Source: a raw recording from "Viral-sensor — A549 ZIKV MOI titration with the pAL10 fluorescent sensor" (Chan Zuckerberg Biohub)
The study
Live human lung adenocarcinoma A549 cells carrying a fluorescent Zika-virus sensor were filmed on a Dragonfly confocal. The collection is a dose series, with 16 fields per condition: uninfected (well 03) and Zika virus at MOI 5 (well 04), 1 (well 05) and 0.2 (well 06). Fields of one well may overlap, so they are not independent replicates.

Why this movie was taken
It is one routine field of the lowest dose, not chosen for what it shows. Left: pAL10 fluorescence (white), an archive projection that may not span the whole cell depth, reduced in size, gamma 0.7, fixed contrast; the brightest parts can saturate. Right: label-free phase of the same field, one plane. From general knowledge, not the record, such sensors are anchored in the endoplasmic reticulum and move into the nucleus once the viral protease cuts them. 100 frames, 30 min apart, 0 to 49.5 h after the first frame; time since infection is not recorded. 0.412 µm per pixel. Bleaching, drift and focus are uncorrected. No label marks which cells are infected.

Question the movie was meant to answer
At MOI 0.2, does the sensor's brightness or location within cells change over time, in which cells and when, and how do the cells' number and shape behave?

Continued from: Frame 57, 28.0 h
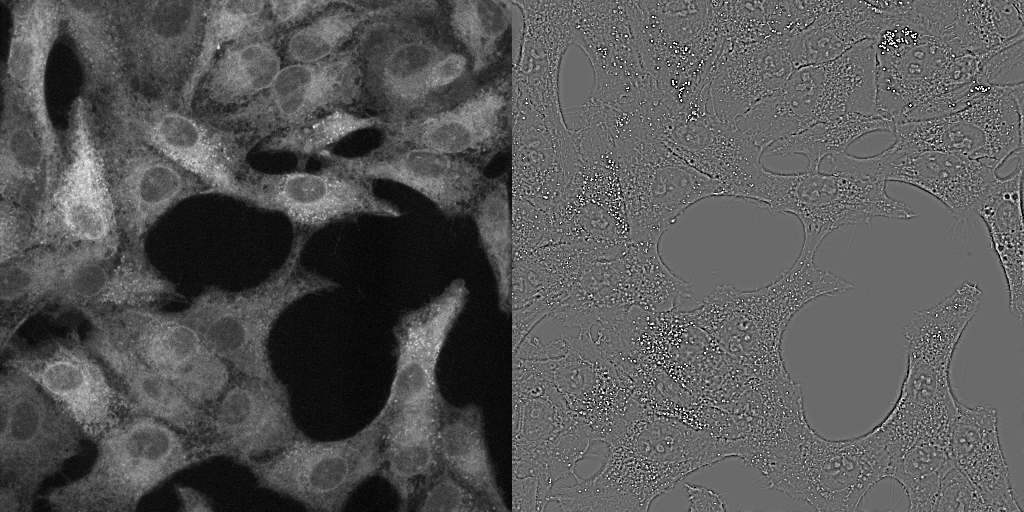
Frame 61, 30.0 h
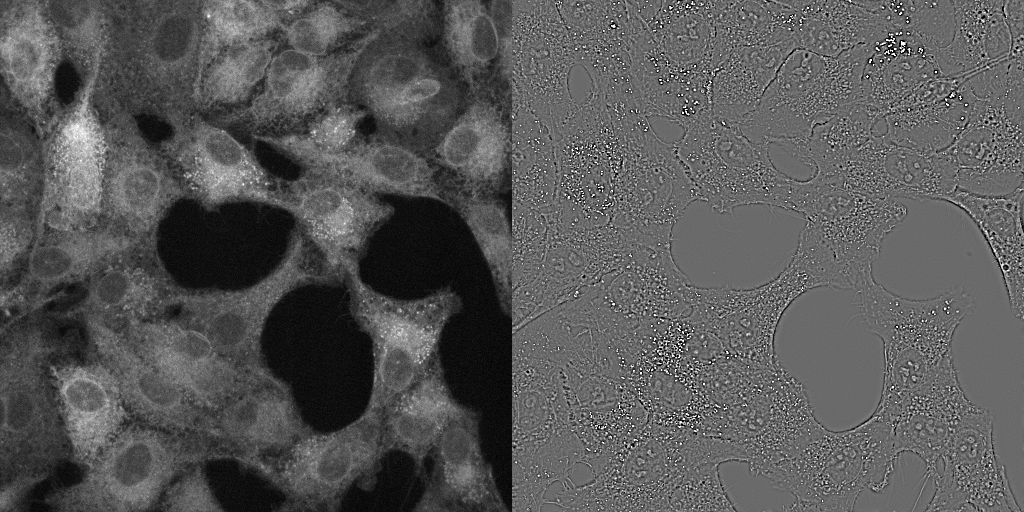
The punctate daughter on the bridge cell's tip and the lower-right cell close the distance between their groups, with no convincing protease-driven sensor shift. The daughter's pointed process broadens into a ruffling front by 28.5 h, then turns down beside the bridge cell. By 29.5 h, the lower-right cell has thrown out a broad, thin lamella, with little ER signal, and the three meet at its tip. The lamella narrows by 30.0 h but the junction holds, so open substrate is now divided into separate holes. Actin probably advances these fronts before the ER fills them.

The daughter's puncta shift from around its nucleus to the side facing the new front, suggesting organelles repolarise with migration. Its nucleus stays darker than the ER; faint bright marks inside could be nuclear-envelope folds, rather than the diffuse filling expected from cleavage.

The bright left cell becomes compact again and its nucleus is masked, leaving its readout unresolved. A small punctate body beside the upper gap rounds up without a visible nucleus; it may be a cell fragment or a cell whose nucleus is hidden. I see no clear division.

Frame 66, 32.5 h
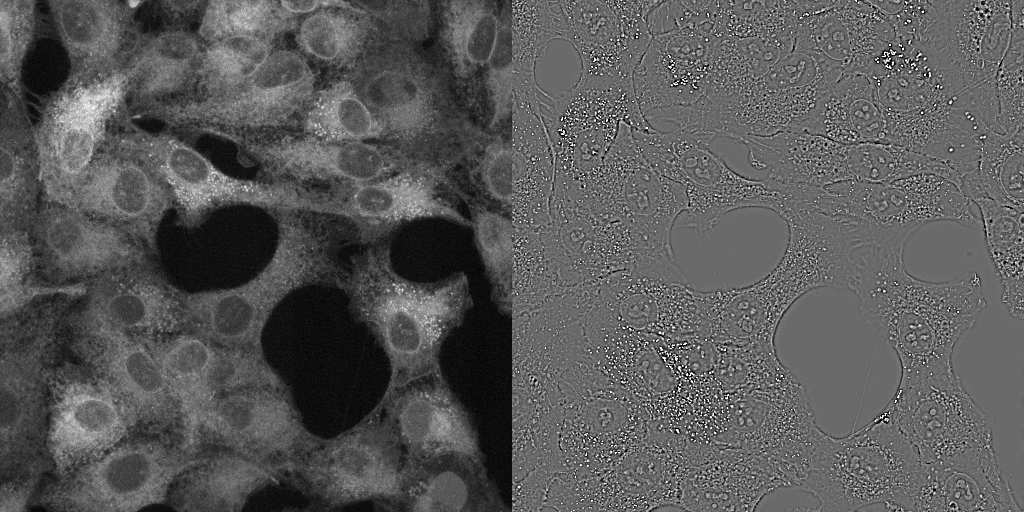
A cell near the lower right corner may be giving the first protease readout. Its nuclear signal is flat until about 31.0 h, then climbs roughly 40% by 32.5 h, when the nucleus is evenly filled, has lost its rim contrast and is about twice as bright as its dim cytoplasm. Phase shows a spread cell with nucleoli, so rounding does not explain this, and loss of ER signal alongside nuclear filling is what cleavage would produce. It remains a candidate, since overlap or uneven focal depth could contribute.

The punctate daughter turns away from the three-way junction. Its front reaches the right-edge cells by about 31.0 h, enclosing the right-hand hole, and by 32.5 h it is stretched thin with puncta on its leading side and a dark nucleus. The sheet behind it thins and tears slightly, probably under traction.

The punctate body was a whole cell: its rimmed nucleus appears by 30.5 h. A broad upper cell rounds up at 31.5 h and re-spreads by 32.0 h, probably after mitosis, though I cannot trace two daughters. The bright left cell's nucleus reappears, rimmed and no brighter than its ER.

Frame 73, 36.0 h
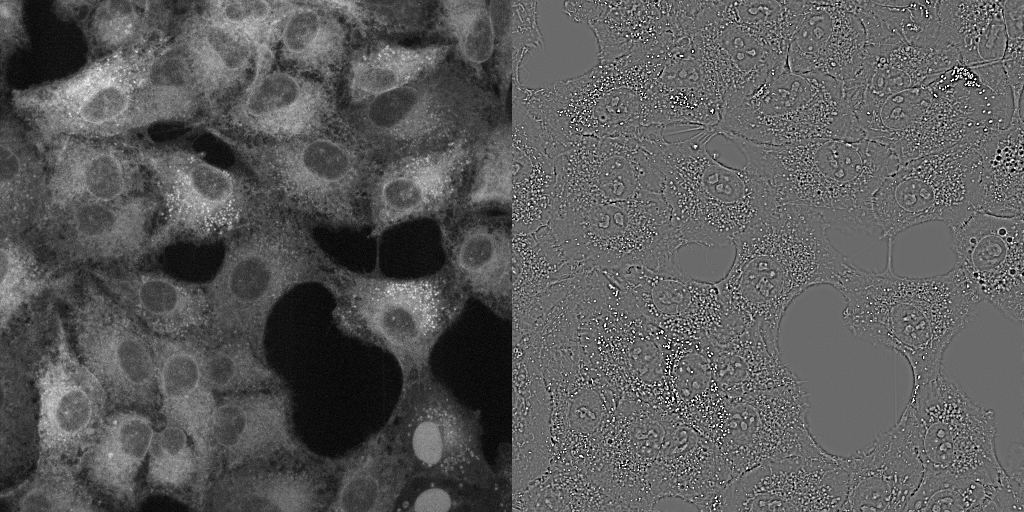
Two neighbouring cells at the lower right now show what protease cleavage of pAL10 should produce, strengthening the candidate from 32.5 h. That cell keeps an evenly bright nucleus, and the cell just above follows: its nuclear signal starts to climb at about 32.5 h, exceeds most of its cytoplasm by 33.5 h and passes even its brightest perinuclear ER by about 35.5 h. By 36.0 h it has roughly doubled and glows above faint ER and scattered puncta. Phase shows it spread with nucleoli, so rounding or thick ER does not explain this. Zika typically needs most of a day per cycle, so the lag of an hour or two suggests near-simultaneous infection, or daughters of one infected cell, rather than transfer after the first readout.

Other nuclei stay darker than their ER, including that of a vacuolated right-edge cell, so vacuoles still do not predict cleavage.

A lower-left cell enters mitosis at 33.5 h and yields two daughters with dark, rimmed nuclei. The sheet between the punctate daughter and the cells below it tears into fibres, leaving a strand by 36.0 h, while the bright left cell extends a pointed front toward the upper-left gap.

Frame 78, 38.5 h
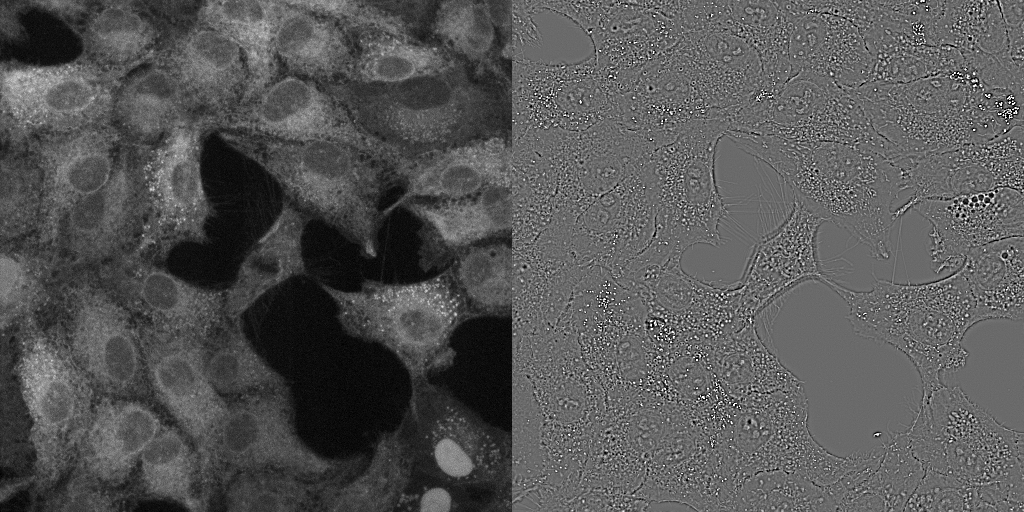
Protease readout persists in the two lower-right neighbours and may be starting elsewhere. Both keep evenly bright nuclei over faint ER and scattered puncta, while phase shows the upper one still spread, so sensor release has not yet visibly cost it its attachment. At the left edge, a third cell's nucleus seems to fill from about 37.5 h and stands above its cytoplasm by 38.5 h. The field edge cuts this cell and its ER was already bright, so it is only a candidate. Its distance from the pair would suggest a separate infection rather than direct spread within this field.

The bridge cell keeps a round, dark nucleus through 38.0 h, then within half an hour contracts to a narrow body over retraction fibres. The irregular dark patch inside is probably condensing chromosomes, but it has not split, so mitosis is unproven. Its withdrawal, with the punctate cell's leftward shift, merges two small gaps into one. That punctate cell's nucleus still shows no excess. The lower-right cell, which touches the upper positive cell, has a hazier nucleus but no clear accumulation, so contact has not brought it a readout.

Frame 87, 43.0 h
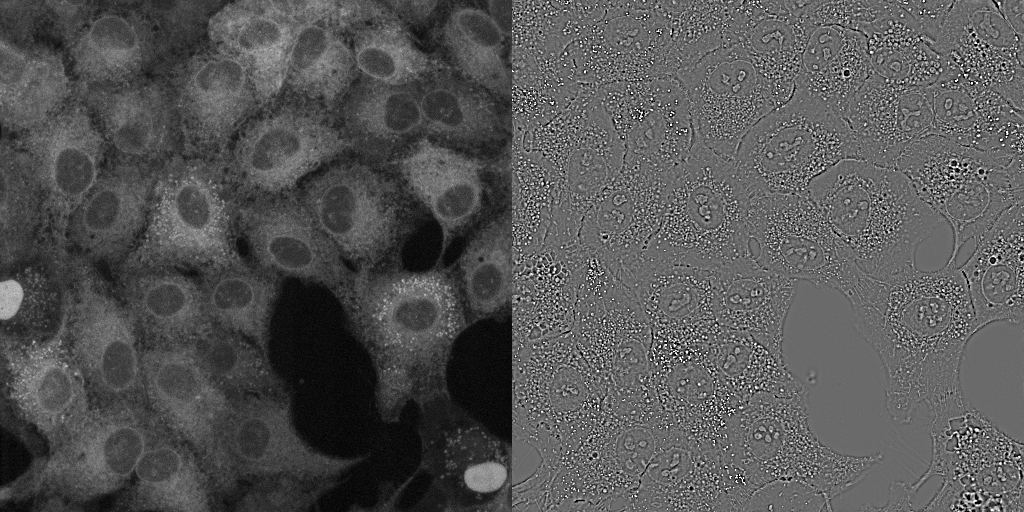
The left-edge candidate from 38.5 h now gives a convincing protease readout. Its nucleus keeps brightening and by 43.0 h far outshines a dim cytoplasm with scattered puncta, matching the lower-right pair. Cleavage has probably used up much of its ER-bound pAL10. Its distance still favours a separate infection, though its history outside the field is unknown.

The upper cell of the pair keeps its bright nucleus, but the nucleus shrinks, from about 165 to 140 µm² between 41.0 and 43.0 h. Phase shows coarse, refractile bodies gathered into a compact mass with clear pockets opening at its edge, which could be vacuoles or other early virus-induced injury. Its thin margin stays spread and still meets the lower-right cell above. Its partner leaves the field around 41 h, so its fate is unknown.

The bridge cell was in mitosis: by 40.0 h two daughters have dark, rimmed nuclei. A broad upper-right cell also divides, appearing as two compact cells at 41.0 h and re-spreading with dark nuclei by 42.0 h. Spreading nearly seals the central gaps. The lower-right cell's nucleus is clearly dark again, so its haziness was not cleavage.

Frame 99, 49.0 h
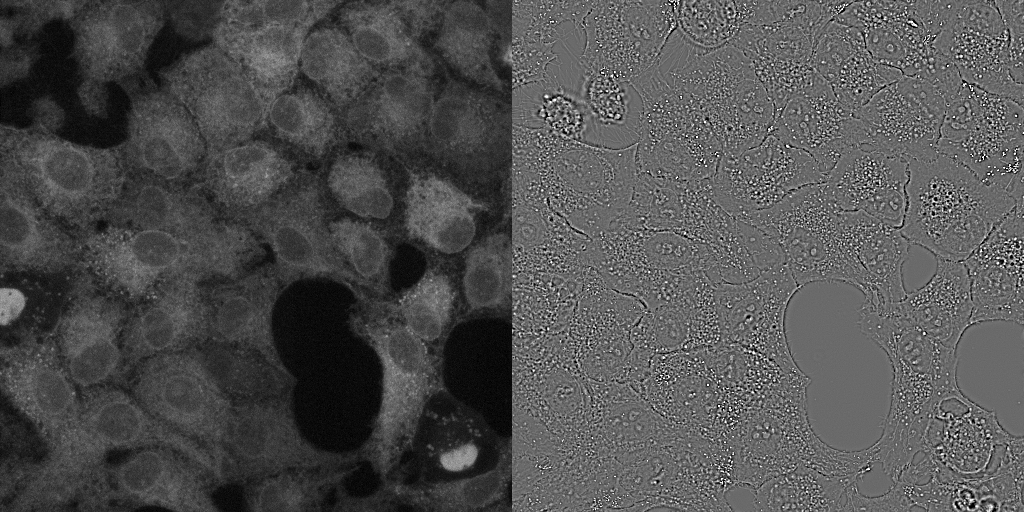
The uninfected-looking A549 cells divide in a burst while protease readout stays confined to the known positive cells. The lower-right cell, long in contact with the upper positive cell, rounds up after 45.0 h and becomes two small bodies on retraction fibres by 46.0 h. Both daughters inherit puncta, re-spread and have rimmed nuclei by 48.0 h. The cell above it pinches in two at 47.0 h, and another further up, with a chromosome-like dark patch then, is two cells by 47.5 h. Paired round bodies in a new upper-left gap suggest a fourth division.

The left-edge cell keeps its bright nucleus. In the remaining lower-right positive cell, the nucleus narrows and turns lobed at 44.5 to 45.5 h, its imaged area falling from about 120 to 65 µm² or less, as the body draws in. The cell then partly re-spreads and the nucleus regains about 110 to 130 µm², but stays indented, and by 49.0 h phase shows a rounded granular mass. This is probably advancing virus-induced injury, although tilt or focus could exaggerate the narrowing; the cell has not visibly detached or lysed.

Nuclear contrast fades across many other cells together, without any nucleus brightening, favouring focus or bleaching over cleavage. A bright sliver at the upper-right edge is too cropped to judge. Within this field, no second wave of infection is evident by 49.0 h.

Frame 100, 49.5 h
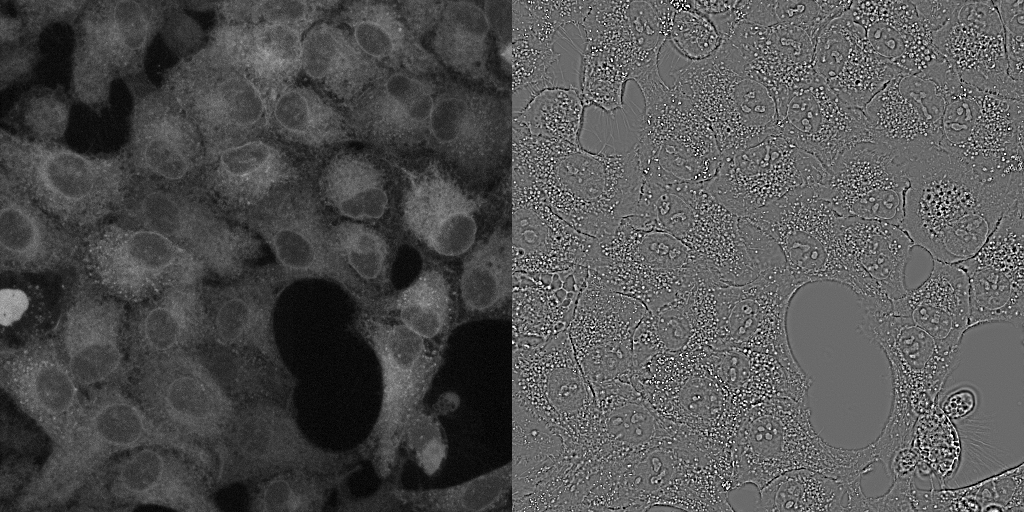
The remaining lower-right positive cell collapses within this half hour, about 16 h after its nucleus first outshone its cytoplasm. Its body pulls in over long retraction fibres and throws out large rounded blebs. The nuclear pAL10 signal dims and no longer stands sharply apart, while adjacent parts of the cell body brighten. Cleaved sensor is probably escaping a failing nuclear envelope, though rounding out of the focal depth could also dim it. Blebbing with abrupt contraction suggests apoptosis, plausibly virus-induced, but one cell with no death marker cannot prove it; it remains attached.

The left-edge positive cell keeps its bright nucleus, so cleavage and collapse are not tightly timed. Elsewhere, sharp rims and dark nuclei return together, so the fading at 49.0 h was focus rather than bleaching. The paired upper-left bodies re-spread over fibres, strengthening the case for division. By the end, no second wave of protease readout is visible in this crowded field.

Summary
PAL10 starts in the ER and nuclear rim of A549 cells. Viral NS2B-NS3 protease should cut it, releasing a reporter into the nucleus, as in a related flavivirus sensor (PMC9640912). For about 31 h no nucleus fills convincingly. The cells instead spread, migrate, make and break contacts, and divide repeatedly from 9 to 10 h onward, crowding the open substrate.

Protease readout then appears in few cells. One lower-right nucleus brightens from about 31 h; its neighbour's starts to climb at about 32.5 h and passes its brightest ER by 35.5 h. ER signal becomes faint in both, as expected if bound sensor is consumed. A distant left-edge cell follows from about 37.5 h and is convincing by 43 h. The first cell leaves the field near 41 h. Its neighbour's nucleus shrinks from 42 to 43 h, turns lobed at 44.5 to 45.5 h and partly recovers; the cell blebs at 49.5 h, probably dying by apoptosis. The left-edge cell keeps its bright nucleus. The remaining cells keep dividing, and no second wave of readout appears.

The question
Partly answered. Sensor location changes in three cells, from ER to nucleus: two lower-right neighbours (31 to 36 h) and one left-edge cell (37.5 to 43 h; obvious at 49.5 h). Sampled frames of two uninfected fields show no such filling, whereas an MOI 5 field shows it in several cells by 12.5 h and many by 20 h, so the shift tracks virus dose. Overall dimming also occurs in uninfected fields, so total brightness is a poor readout.

Cell number rises roughly threefold, from about a dozen, through division and immigration. Shapes go from sparse and tailed to a crowded sheet; only one positive cell visibly collapses (49.5 h). Without an infection label, cleavage is inferred, and cells without readout may still be infected.

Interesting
1. Readout is late and rare. It begins near 31 h here, against 10 to 12.5 h in the MOI 5 field, and sampled frames of two other MOI 0.2 fields show none. These cells may have been infected late by progeny from outside the field, or slowly by few virions. If a new cycle takes this long, the 18 h left after the first readout is too short to exclude spread. The lower-right cell touched a positive neighbour for hours, then divided with dark, rimmed nuclei. Interferon could also limit spread: A549 cells lacking RIG-I make little interferon and let low-dose Zika replicate more (PMC7349056). I am confident of the timing, not of its cause. Test by blocking JAK signalling, staining for envelope protein and filming longer.

2. Readout and collapse are loosely coupled: one cell collapses about 16 h after its nucleus outshone most of its cytoplasm, while the left-edge cell stays intact about 12 h after its nucleus began to fill. Variable viral load or death thresholds could explain this, though the follow-up times differ. Confidence is low with so few cells. Test by tracking many cells with a caspase reporter and viral RNA staining.

3. Sensor puncta and large vacuoles occur in cells with dark nuclei, and puncta pass to daughters. Vacuole-like holes also occur in an uninfected field. The puncta may be lysosomal or ER-phagy cargo and the vacuoles macropinosomes, although Zika can cause ER-derived vacuoles in other cells (PMC6971992). I am fairly sure they do not predict cleavage here, but unsure what they are. Test with LAMP1 and ER markers, dextran uptake and matched counts in uninfected wells.

